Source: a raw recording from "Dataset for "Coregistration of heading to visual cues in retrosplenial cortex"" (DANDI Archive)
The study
The authors image calcium activity in posterior dysgranular retrosplenial cortex of awake, head-fixed mice in a round, air-floated chamber with visual cues on its wall, and ask how this cortex aligns the sense of heading with visual landmarks. They record local excitatory neurons, or axons from the anterodorsal thalamus or higher visual areas.

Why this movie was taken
It is one of many recordings, not chosen for what it shows. Male mouse SKKS094 (Slc17a7-Cre, AAV-Syn-GCaMP6s in the anterodorsal thalamic nucleus); thalamic axons are imaged, and stray labelled cell bodies or dendrites may show. A motor turns chamber wall and floor around the mouse; the wall pattern (stars and bars) repeats every 180 degrees. First rotation block, lit according to the protocol. Heading starts at 73 degrees; full turns end at 19.0, 37.8 and 56.3 s. Cue positions were not recorded. Left: GCaMP fluorescence, fixed contrast. Right: dF/F against each pixel's 25th percentile in this clip, black -24.3% to white +234.1%. 150 frames, 0 to 59.6 s, 0.4 s apart (4 raw frames averaged; timing assumes 10 frames/s, though the file states about 20). 1.82 µm per pixel. Sideways motion corrected; focus shifts remain. An excerpt of a longer recording.

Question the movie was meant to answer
Does calcium activity in these axons vary with heading relative to the chamber, and if so, where and at which headings?

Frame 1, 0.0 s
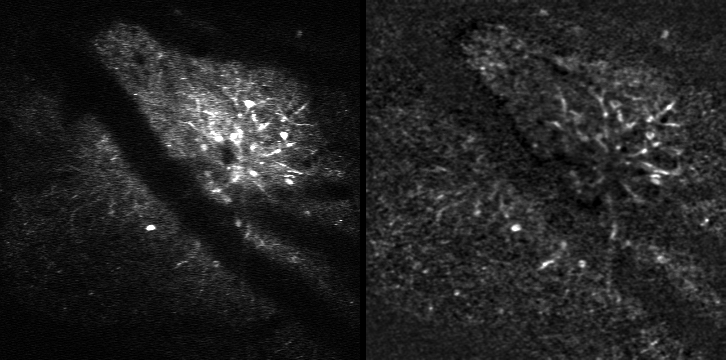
Anterodorsal thalamic neurons carry a head-direction signal, each firing most around a preferred heading, and their axons deliver it to retrosplenial cortex, where it can be combined with visual landmarks. Calcium entering active boutons brightens GCaMP6s. The chamber turns around the head-fixed mouse at about 19 degrees per second, so its vestibular organs report little turning. Any heading signal must rest on vision, including the landmarks, and perhaps on the paws as the floor moves under them; in other work the system also uses proprioceptive and motor signals (PMC9770022). The pattern repeats every 180 degrees, so a purely visual response could recur twice per turn, whereas a true heading signal should recur once. GCaMP6s decays over a second or more, smearing activity across tens of degrees.

At 73 degrees, labelled neuropil fills a wedge of cortex, probably dense fine axons and boutons, bordered by dark bands that are probably blood vessels. Within it, thick processes radiate among bright, solid bodies of up to about 15 µm. These look more like dendrites and somata of stray labelled local neurons than thalamic axons. Many of them, and a compact body across the vessel, exceed their own baseline, while most neuropil stays near it. Calcium may be elevated there, but some bodies exceed baseline only at their rims, and dark spots lie beside the bright processes, so focus may differ too. One frame cannot show heading tuning; repetition across turns is needed.

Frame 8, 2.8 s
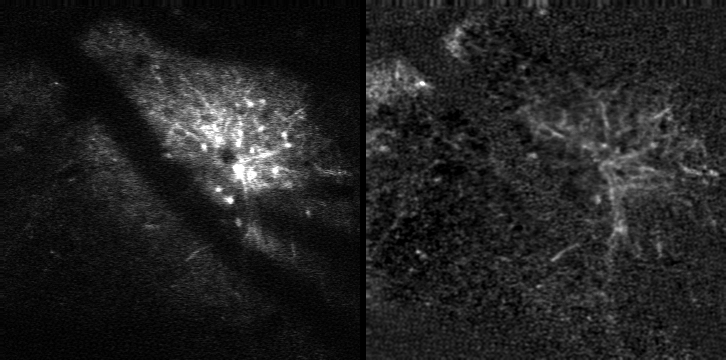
Stray dendrites probably lose calcium after firing that began before the clip, and then the cortex moves abruptly along the optical axis, perhaps as the mouse moves or braces. The turn has covered about 53 degrees. Until 2.0 s the compact body across the vessel and the vessel border hold, while the radiating processes fade slowly. A faint trunk beyond the wedge's deeper corner loses about a third of its signal, and a branch across the vessel about three quarters. That pace in a held slice fits GCaMP6s decay, although slight drift could add to it.

From 2.4 s the slice starts to change. By 2.8 s the compact body has vanished, the vessel outline has changed and another set of branches has appeared. GCaMP6s decay could not remove a cell and reshape a vessel border in 0.4 s. The new slice shows branches converging on a thick trunk that extends across the dark band, supporting stray dendrites rather than fine thalamic axons. The shift hides whether this tree has also just become active. The axon-rich neuropil shows no response that can be separated from the movement.

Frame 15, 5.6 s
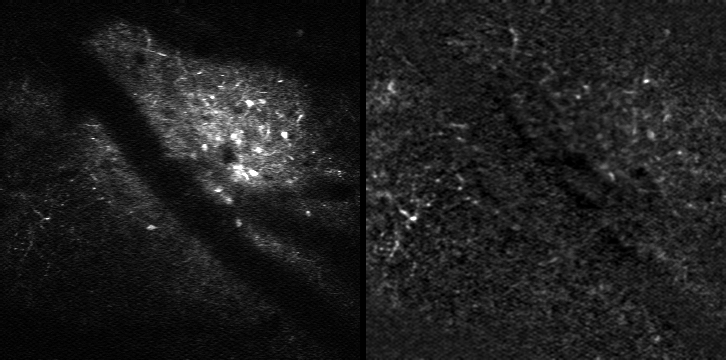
The stray neuron's dendritic tree probably falls quiet here, before the cortex drifts back along the optical axis. The trunk crossing the dark band and its radiating branches lose about half their brightness between 3.2 and 4.4 s. Over the same time the diffuse patches at the wedge tip and across the vessel stay at least as bright, and the compact body stays lost, so the slice hardly changes. GCaMP6s decay is then the simpler explanation, and the tree was probably active when it came into view.

Only from 4.8 s do the patches fade, as the dark vessel band becomes better defined and the compact body partly returns, marking a new slice. Across the vessel, a thin, beaded, branching process emerges by 4.8 s and sharpens by 5.6 s. Its beads resemble boutons, making it a better candidate for a thalamic axon than the thick branches. Another thin fibre appears near the wedge tip between 5.2 and 5.6 s. Either could be newly active or simply newly in focus.

The wedge neuropil now lies near baseline, without a distinct response. About 106 degrees into the first turn, heading tuning cannot yet be judged.

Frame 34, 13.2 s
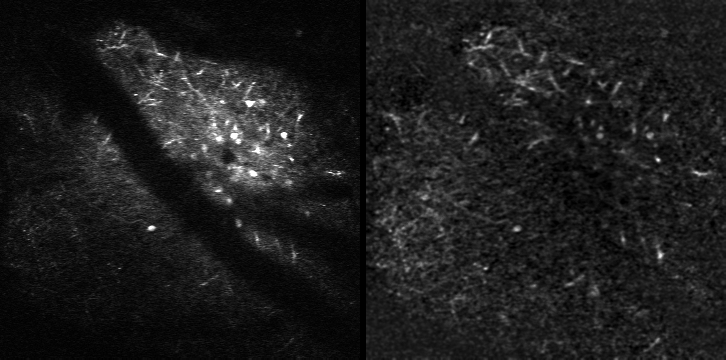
Upper-wedge neurites probably fire at least twice here, between movements of the cortex back and forth along the optical axis. The diffuse patches at the wedge tip and across the vessel return by 6.0 s as the beaded fibre changes shape. By 8.0 s the fibre has regained its earlier V shape while the patches dim, as if nearly the same slice had returned, so its earlier appearance may have been refocusing.

From 8.4 s the compact body is back and the vessel border is sharp. In this slice a forked neurite in the upper wedge brightens to a peak at 9.2 s and loses about 40 percent by 10.4 s, as calcium entering and then leaving a spiking branch would produce. At 10.8 to 11.2 s another excursion takes the compact body away and brings the patches back. A bright branched process then crosses the upper wedge by 12.0 s and halves by about 13.6 s while the slice holds; its onset could be refocusing, but its decline fits GCaMP6s decay. Short segments also brighten in the wedge tip, and a fine mesh across the vessel rises only at 13.2 s, after the slice has settled, so active thalamic axons are plausible there.

The fork peaks about 170 degrees and the mesh about 250 degrees into the turn. Tuning would require each to recur at its own heading.

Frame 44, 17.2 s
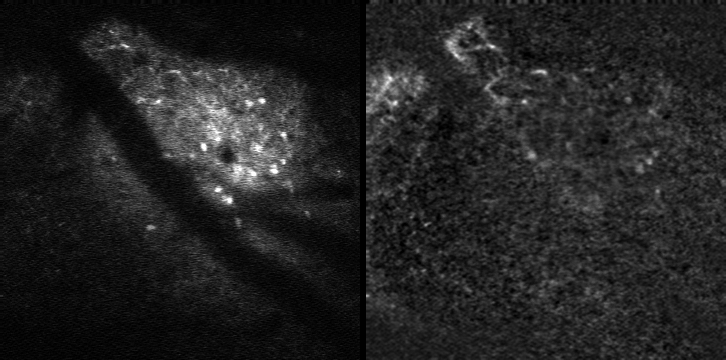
Individual neurites again give good evidence of calcium transients, probably from spike bursts invading a branch. Between 14.0 and 14.4 s the forked process in the upper wedge brightens along its length, while compact spots and the vessel border stay put. By 14.8 s a second branched process lights up at the wedge's far side. Both then dim to about half over one to two seconds, as GCaMP6s would. Their thin form suits thalamic axons, but stray dendrites remain possible.

The fork has the same shape and place as the one that peaked at 9.2 s, so one neurite has probably fired twice. The mesh across the vessel fades by 16.4 s. By 17.2 s the vessel border and spots have changed and diffuse patches have returned at the wedge tip and across the vessel, so focus has probably shifted again.

The two onsets come roughly 270 to 285 degrees into the turn, but the fork's first peak came near 170 degrees. One neurite active at two headings about 100 degrees apart in the same turn is not what a single sharp preferred heading predicts.

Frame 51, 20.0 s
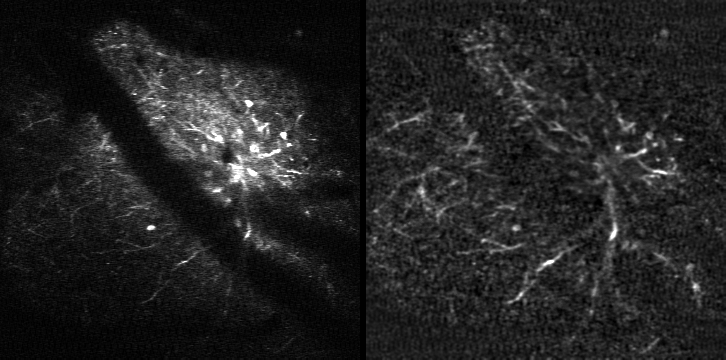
A stray local neuron probably fires strongly here, sending calcium through a whole dendritic tree. The cortex first settles: the diffuse patches fade and the compact body across the vessel is sharp by 18.0 s. With the compact body, vessel border and wedge tip nearly steady, the trunk crossing the dark band and a branch beyond it brighten by 18.8 s, and more branches on both sides of the vessel join them. The trunk rises several-fold from 18.4 s to its peak at 19.6 s and has begun to dim by 20.0 s. A refocused process would not rise and turn over while its surroundings hold. In visual cortex, apical tufts likewise show calcium transients that spread through the whole tuft (PMC6974354), so this could be the tuft of a local pyramidal neuron rather than thalamic axons.

By 20.0 s, thin branching processes spread across the far side of the vessel while the trunk stays bright. They could be thalamic axons or other dendrites becoming active.

The first turn ended at 19.0 s, so the tree peaks close to its starting heading, where a faint trunk and branch were already dimming as the clip opened. This resembles once-per-turn tuning, but the tree was also visible about 50 degrees into the first turn, and two occasions cannot establish a heading response.

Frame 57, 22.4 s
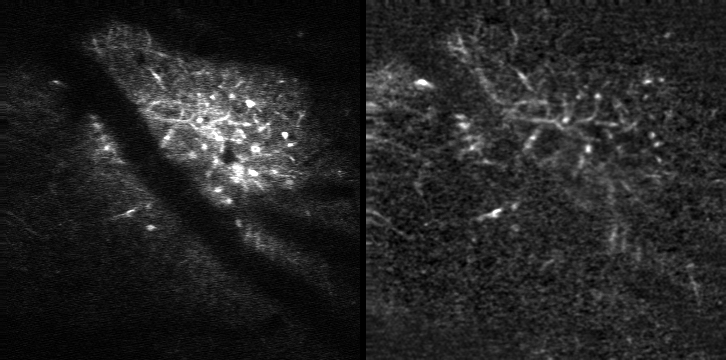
Several neurites, probably dendrites of different stray neurons, fire in succession here as the first tree falls quiet. The compact body, vessel border and most spots hold from 20.0 to 22.0 s. In that held slice the trunk fades smoothly, halving in about two seconds as GCaMP6s does after firing stops. Meanwhile a tuft beside the vessel, with two long, slender branches, brightens about fourfold between 20.0 and 21.2 s, and a node with radiating branches lights up inside the wedge by 20.8 s. Such staggered rises among neighbouring arbors fit separate bursts of firing; a shared shift of focus would change them together.

By 22.4 s the slender branches nearly vanish and diffuse patches return, too quickly for GCaMP6s decay, so the cortex has probably shifted abruptly along the optical axis. The compact body and the wedge's branched node dim less, as thicker structures would.

The tuft and node rise about 20 to 50 degrees into this turn. The slice at that stage of the first turn was different for part of the time, so their absence then cannot be read as a lack of tuning.

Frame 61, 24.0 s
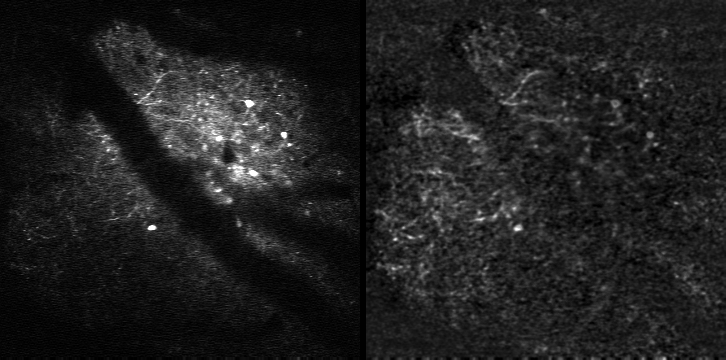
The arbors that fired around 21 s lose calcium here while a forked neurite in the upper wedge begins a new transient. The excursion at 22.4 s reverses: by 23.2 s the patches are gone and the compact body is sharp. The tuft beside the vessel recovers part of its signal at 22.8 s and then keeps fading, and the wedge's branched node loses about half its brightness between 22.8 and 24.0 s. Such fading, continued through and after a brief shift, fits GCaMP6s decay better than gradual defocus. A mesh across the vessel appears at 23.2 to 23.6 s as the slice settles, so it may be active axons or fibres returning to focus.

The fork, nearly absent at 23.6 s, brightens along its length by 24.0 s while nearby spots and vessel borders largely hold, as if spikes had invaded its branches.

Its shape and place match the fork of 9.2 and 14.4 s, so this is probably the same neurite, now active about 95 degrees into the turn. The last two onsets are roughly half a turn apart, as the repeating wall pattern could produce, but the first, near 170 degrees, fits neither that spacing nor once-per-turn heading tuning.

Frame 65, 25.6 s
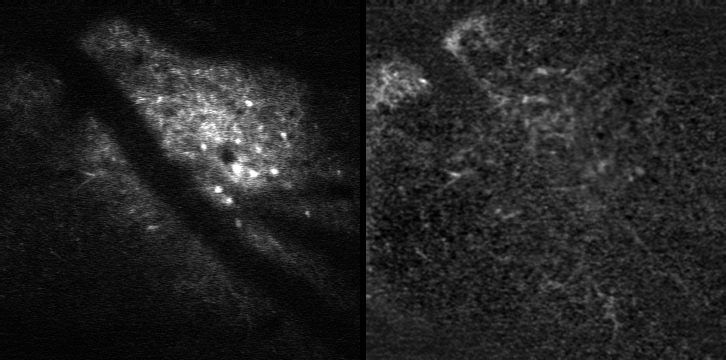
The forked neurite and others fire a burst here, giving another clear calcium transient before the focus shifts. From 24.0 to 24.4 s the fork brightens steeply and more branches join it, while a long, slender fibre across the vessel lights up from 24.4 s and is brighter at 24.8 s. The compact body, bright spots and vessel border barely change, which strengthens the case for activity. The branches could belong to one arbor or to several neurites active together. The nearby mesh dims, so slight defocus may contribute.

By 25.2 s the cortex has probably moved along the optical axis: the compact body almost disappears, the long fibre is nearly lost, and a V-shaped fibre appears where its upper end had been. Despite the similar form, it lies far from the V-shaped fibre of 5.6 and 8.0 s and is a different neurite. Diffuse patches then return at the wedge tip and across the vessel. This hides the transient's early decay.

The transient peaks about 105 to 110 degrees into the turn. The first turn showed a different slice at that heading, so its failure to appear then says little about tuning.

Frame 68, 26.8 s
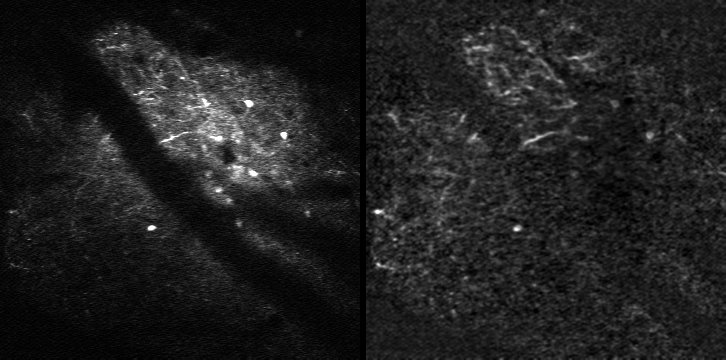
The cortex probably moves back along the optical axis, and when the slice returns the fork and the slender fibre have lost most of their signal. By 26.0 s the diffuse patches at the wedge tip and across the vessel give way to a fine mesh, and the compact body reappears. The long fibre is back with the V-shaped fibre at its upper end, which suggests one branching neurite, but it is much dimmer than at 24.8 s, and so is the fork. Falling calcium probably explains part of this loss; slightly different depth may explain the rest. By 26.4 s another bright spot has emerged far across the vessel, and several deeper wedge spots have dimmed.

A bright neurite beside the vessel, inside the wedge, appears at 26.0 s, strengthens by 26.4 s and holds through 26.8 s, and thin curved branches brighten around the wedge tip. They continue to rise after the compact body has steadied, so calcium entry is plausible, but their first appearance coincides with the focus change. About 150 degrees into this turn, the slice again differs from the first turn's, preventing a tuning comparison.

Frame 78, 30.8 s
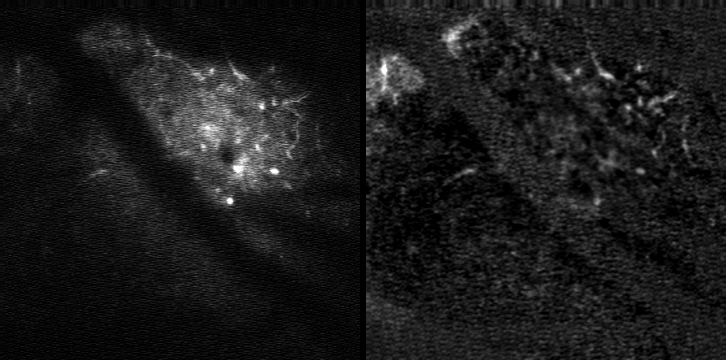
Thalamic axons or stray local neurites probably become active together here, giving another strong case for calcium signalling. A brief defocus blurs fine structure at 28.0 to 28.4 s, but by 28.8 s the compact body, vessel border and deeper wedge spots match those at 27.6 s. Against that similar slice, a long process entering the wedge and a cluster of spots at its far side have brightened. They peak by 29.2 s, when a slender fibre across the vessel begins to rise, peaking at 30.0 s. Separate onsets suggest several branches or neurites firing in succession, although small residual focus differences could contribute.

The slender fibre has the place and shape of the one that lit up at 24.4 to 24.8 s, so the same neurite has probably fired twice, about 100 degrees of heading apart. That is not what one sharp preferred heading would give.

The neurite beside the vessel fades from 26.8 s while the compact body stays, so falling calcium is plausible there. By 30.4 s the long process has lost about a quarter of its signal. At 30.8 s the compact body is lost and diffuse patches return, so the cortex has probably moved along the optical axis again, hiding the rest of the decay. The activity spans roughly 180 to 215 degrees into the turn.

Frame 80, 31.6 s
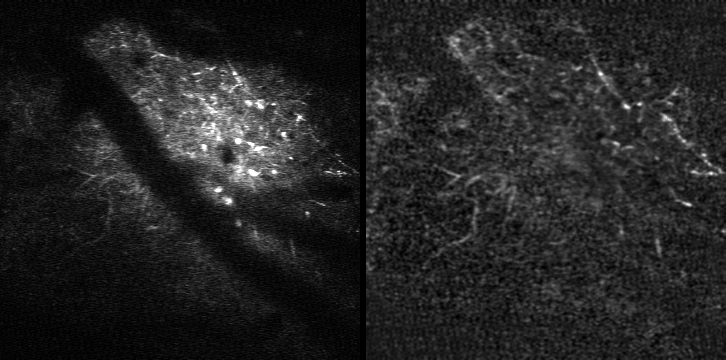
The cortex probably moves along the optical axis again, in two steps, carrying the focal plane from a blurred slice into one rich in fine neurites. At 31.2 s the diffuse patches at the wedge tip and across the vessel remain, although their detail has changed. By 31.6 s they have broken up, the vessel border is crisp, short segments crowd the wedge, and a mesh with a long branching fibre has appeared across the vessel. So many changes at once fit refocusing better than synchronous firing.

At the wedge's far side, a thin fibre is faint at 31.2 s and is a bright string of beads by 31.6 s. The beads resemble boutons, making it a good thalamic-axon candidate, but the focus change leaves its activity uncertain.

This is about 240 degrees into the turn, near the heading at which a similar mesh rose at 13.2 s. That mesh rose in a slice that had already settled, and this one arrives with a shift, so the match is not evidence of tuning.

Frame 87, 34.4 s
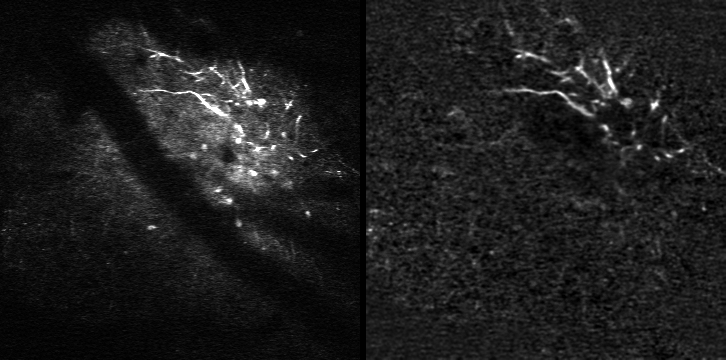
Neurites in the upper wedge probably become active in sequence, though slow focus drift contributes. Between 31.6 and 32.4 s a long, smooth process and a shorter one beside it brighten as the compact body reappears across the vessel, so their onset may be partly refocusing. From 32.4 s the compact body, vessel border and many wedge spots largely hold, yet new branches light up nearer the wedge tip by 33.6 s and extend through 34.4 s, when segments at the far side join them. That selective spread fits spike-driven calcium entry. The long process stays bright for two seconds, suggesting continued firing or stable focus. Its taper suits a stray dendrite better than a thalamic axon.

The far-side beaded fibre and the mesh across the vessel fade, by falling calcium or drift.

The later onsets, at roughly 280 to 295 degrees, overlap the previous turn's 270 to 285, but the neurites differ: the fork that fired then stays dark now. A branch along the wedge's upper edge also matches one already lit at 29.6 to 30.4 s, about 80 degrees earlier in this turn. The shared heading is therefore weak evidence of tuning.

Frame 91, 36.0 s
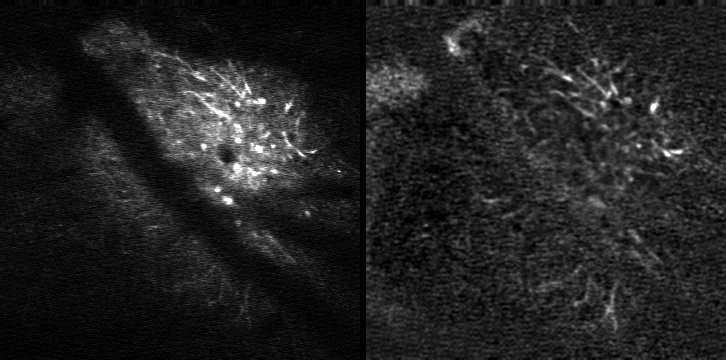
The cortex probably rocks along the optical axis, away, back and away again within about 1.2 s, perhaps because the mouse is moving, while calcium in the long upper-wedge process may be falling. By 35.2 s the compact body across the vessel is lost, diffuse patches return and the long process shrinks to its thicker part. At 35.6 s the body and the full process are back and the patches nearly gone; by 36.0 s this reverses again. Calcium decay cannot explain such a reversible loss. The process is dimmer at 35.6 s than at 34.4 s, though, in a similar slice, which fits slow GCaMP6s decay or imperfect refocusing.

At the wedge's far side, a forked neurite is longer and brighter at 35.6 s than at 34.8 s, and a curved segment stays bright through 36.0 s despite the shift, so both are candidates for activity. Fine branches appear farther along the vessel's opposite side by 35.6 s and change shape by 36.0 s, more like fibres crossing focus.

This spans roughly 295 to 325 degrees, without a reliable tuning comparison.

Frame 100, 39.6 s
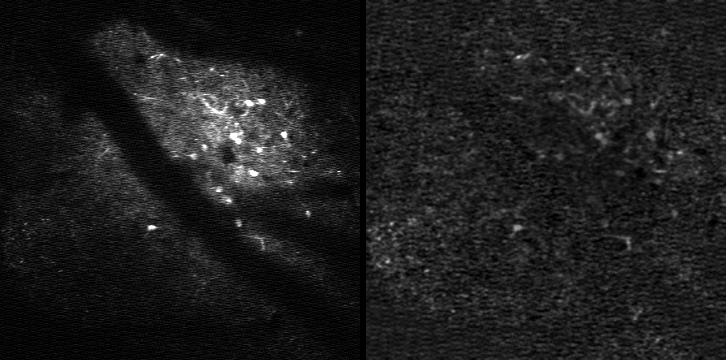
The neurites that lit up late in the second turn probably fall quiet as it ends. From 36.0 to 37.6 s the diffuse patches, vessel border and many wedge spots hold nearly steady, yet the remaining upper-wedge branches dim gradually, as does the curved far-side segment. That pace in a similar slice fits GCaMP6s decay after firing stops. The abrupt loss of the fine branches across the vessel by 36.8 s fits defocus better.

From 38.4 s the cortex probably moves back along the optical axis: the patches fade and are gone by 39.2 s, as the compact body returns. A hooked neurite in the strip of tissue between the main vessel and its side branch emerges by 38.4 s, peaks at 38.8 s and dims through 39.6 s while the compact body stays sharp, so falling calcium is plausible. A short fibre near the wedge tip brightens at 39.6 s in a held slice, a likely onset of activity.

About 25 to 35 degrees into the third turn, the stray neuron's trunk and tree are dark, although the compact body, vessel border and patches look much as they did when the tree was bright at 20.0 s. Its activity near the starting heading has not recurred this turn, although the earlier shift could have hidden a brief burst.

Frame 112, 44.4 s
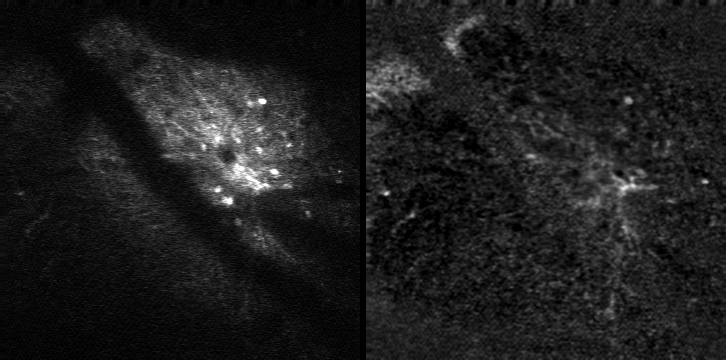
Neurites across the wedge probably become active together here, although slow focus drift contributes. From 39.6 to 43.6 s the compact body and vessel border hold nearly steady while radiating branches emerge by 41.2 s, strengthen to a peak near 42.8 s and stay bright to 43.6 s. A cluster at the wedge's deeper corner and the processes below it brighten in step. This spread fits repeated spiking that builds GCaMP6s signal, but segments near the wedge tip fade and some branches shift, as slanted neurites would while crossing focus. The radial arrangement suits a stray neuron's dendrites better than thalamic axons.

By 44.0 s the branches are already dimming in the held slice, as calcium would when firing slows. By 44.4 s the compact body is lost, the branches blur and diffuse patches return, so the cortex has probably moved along the optical axis again, hiding the rest of the decay.

The peak, roughly 95 to 115 degrees into the turn, matches the fork's heading last turn, but these are different neurites, and the fork itself stays dim. This is not recurrence of one heading response.

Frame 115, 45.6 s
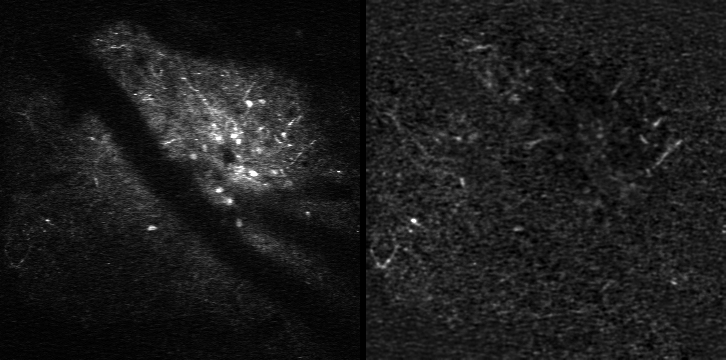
The cortex probably moves back along the optical axis, so this change looks like refocusing rather than a new response to heading. By 44.8 s the diffuse patches fade and a bright node with radiating thin branches appears far across the vessel. By 45.2 s the compact body is back and the node has lost most of its branches, too fast for GCaMP6s decay, while looped and beaded fibres take their place. The radial branches in the wedge's deeper corner fade through 44.8 s; falling calcium may contribute. At the wedge's far side, a beaded string is bright at 45.2 and 45.6 s, a possible thalamic axon whose activity remains unclear.

Diffuse patches were present about 125 to 130 degrees into all three turns, and around 325 degrees into the first two. But such excursions have come every few seconds at many headings, and the first turn's pattern of depth does not resemble the second's. These coincidences may be chance, and the mouse's own irregular movements explain them as well as any coupling to the rotation.

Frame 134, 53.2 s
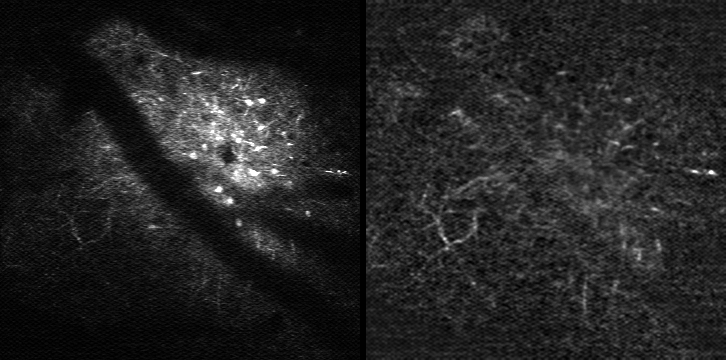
A long neurite along the wedge's upper edge and another across the vessel probably fire here, between two excursions along the optical axis. The upper neurite brightens from 46.0 to 47.6 s while the compact body stays in view. It has the place and shape of the one lit at 29.6 to 30.4 and 34.0 s. A winding process across the vessel lights up from 47.2 to 47.6 s, too late and too locally for refocusing alone. At 48.0 s the compact body is lost and the wedge blurs, but both neurites survive the shift. As the slice recovers, the winding process fades over about two seconds, as GCaMP6s would, while the upper neurite stays bright until 51.2 s.

At 52.4 s the cortex shifts again: the compact body dims, the patches return and the upper neurite drops, so its loss is mostly defocus. By 53.2 s, in a slice close to that at 52.0 s, the wedge neuropil is about a fifth brighter, a string of spots beyond its far side has lit up and curved fibres have appeared across the vessel. These could be thalamic boutons and axons driven as the mouse moves, or a small remaining change of depth.

The upper neurite peaks near 190 degrees; earlier it was bright near 205 to 220 and 285 degrees, so it follows no single heading. Excursions near 210 degrees also occurred in the first turn, but those near 230 and 285 degrees show that their headings vary.

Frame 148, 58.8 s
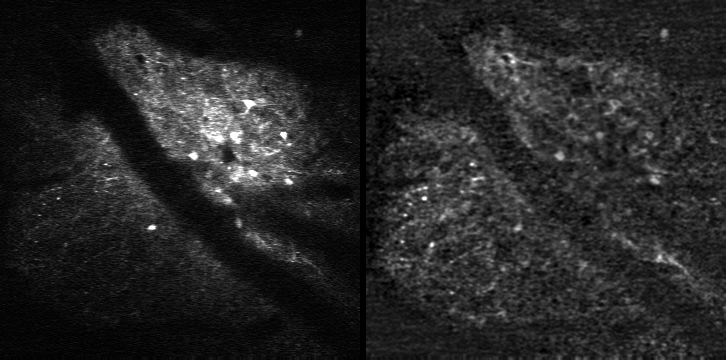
The neurite along the wedge's upper edge probably fires again before the cortex moves along the optical axis. From 54.0 to 56.0 s the compact body, vessel border and most wedge spots hold. In that slice the neurite brightens from 54.4 s, peaks by 55.2 s and dims by 56.0 s, as calcium entry and GCaMP6s decay would produce. Its shape matches the one at 47.6 s. The beaded string beyond the far side fades to about half from 53.2 to 55.6 s, also at a calcium-like pace, and the beads could be thalamic boutons.

By 56.8 s the compact body is lost and a curved process outlines the wedge tip, marking a focus excursion. When the body returns at 57.6 s the string is bright again and the wedge neuropil is about a quarter brighter than before. From 58.0 to 58.8 s, while the body and border largely hold, bead-like spots and the neuropil across the vessel rise and the string fades. Axon activity spreading after the movement could explain this, but the wedge tip narrows, so slow drift may contribute.

The upper neurite peaks near 340 degrees, after peaking near 190 degrees earlier in this turn, so it shows no single preferred heading. About 50 degrees into the fourth turn the stray trunk is not clearly visible, in a different slice from the first turn's.

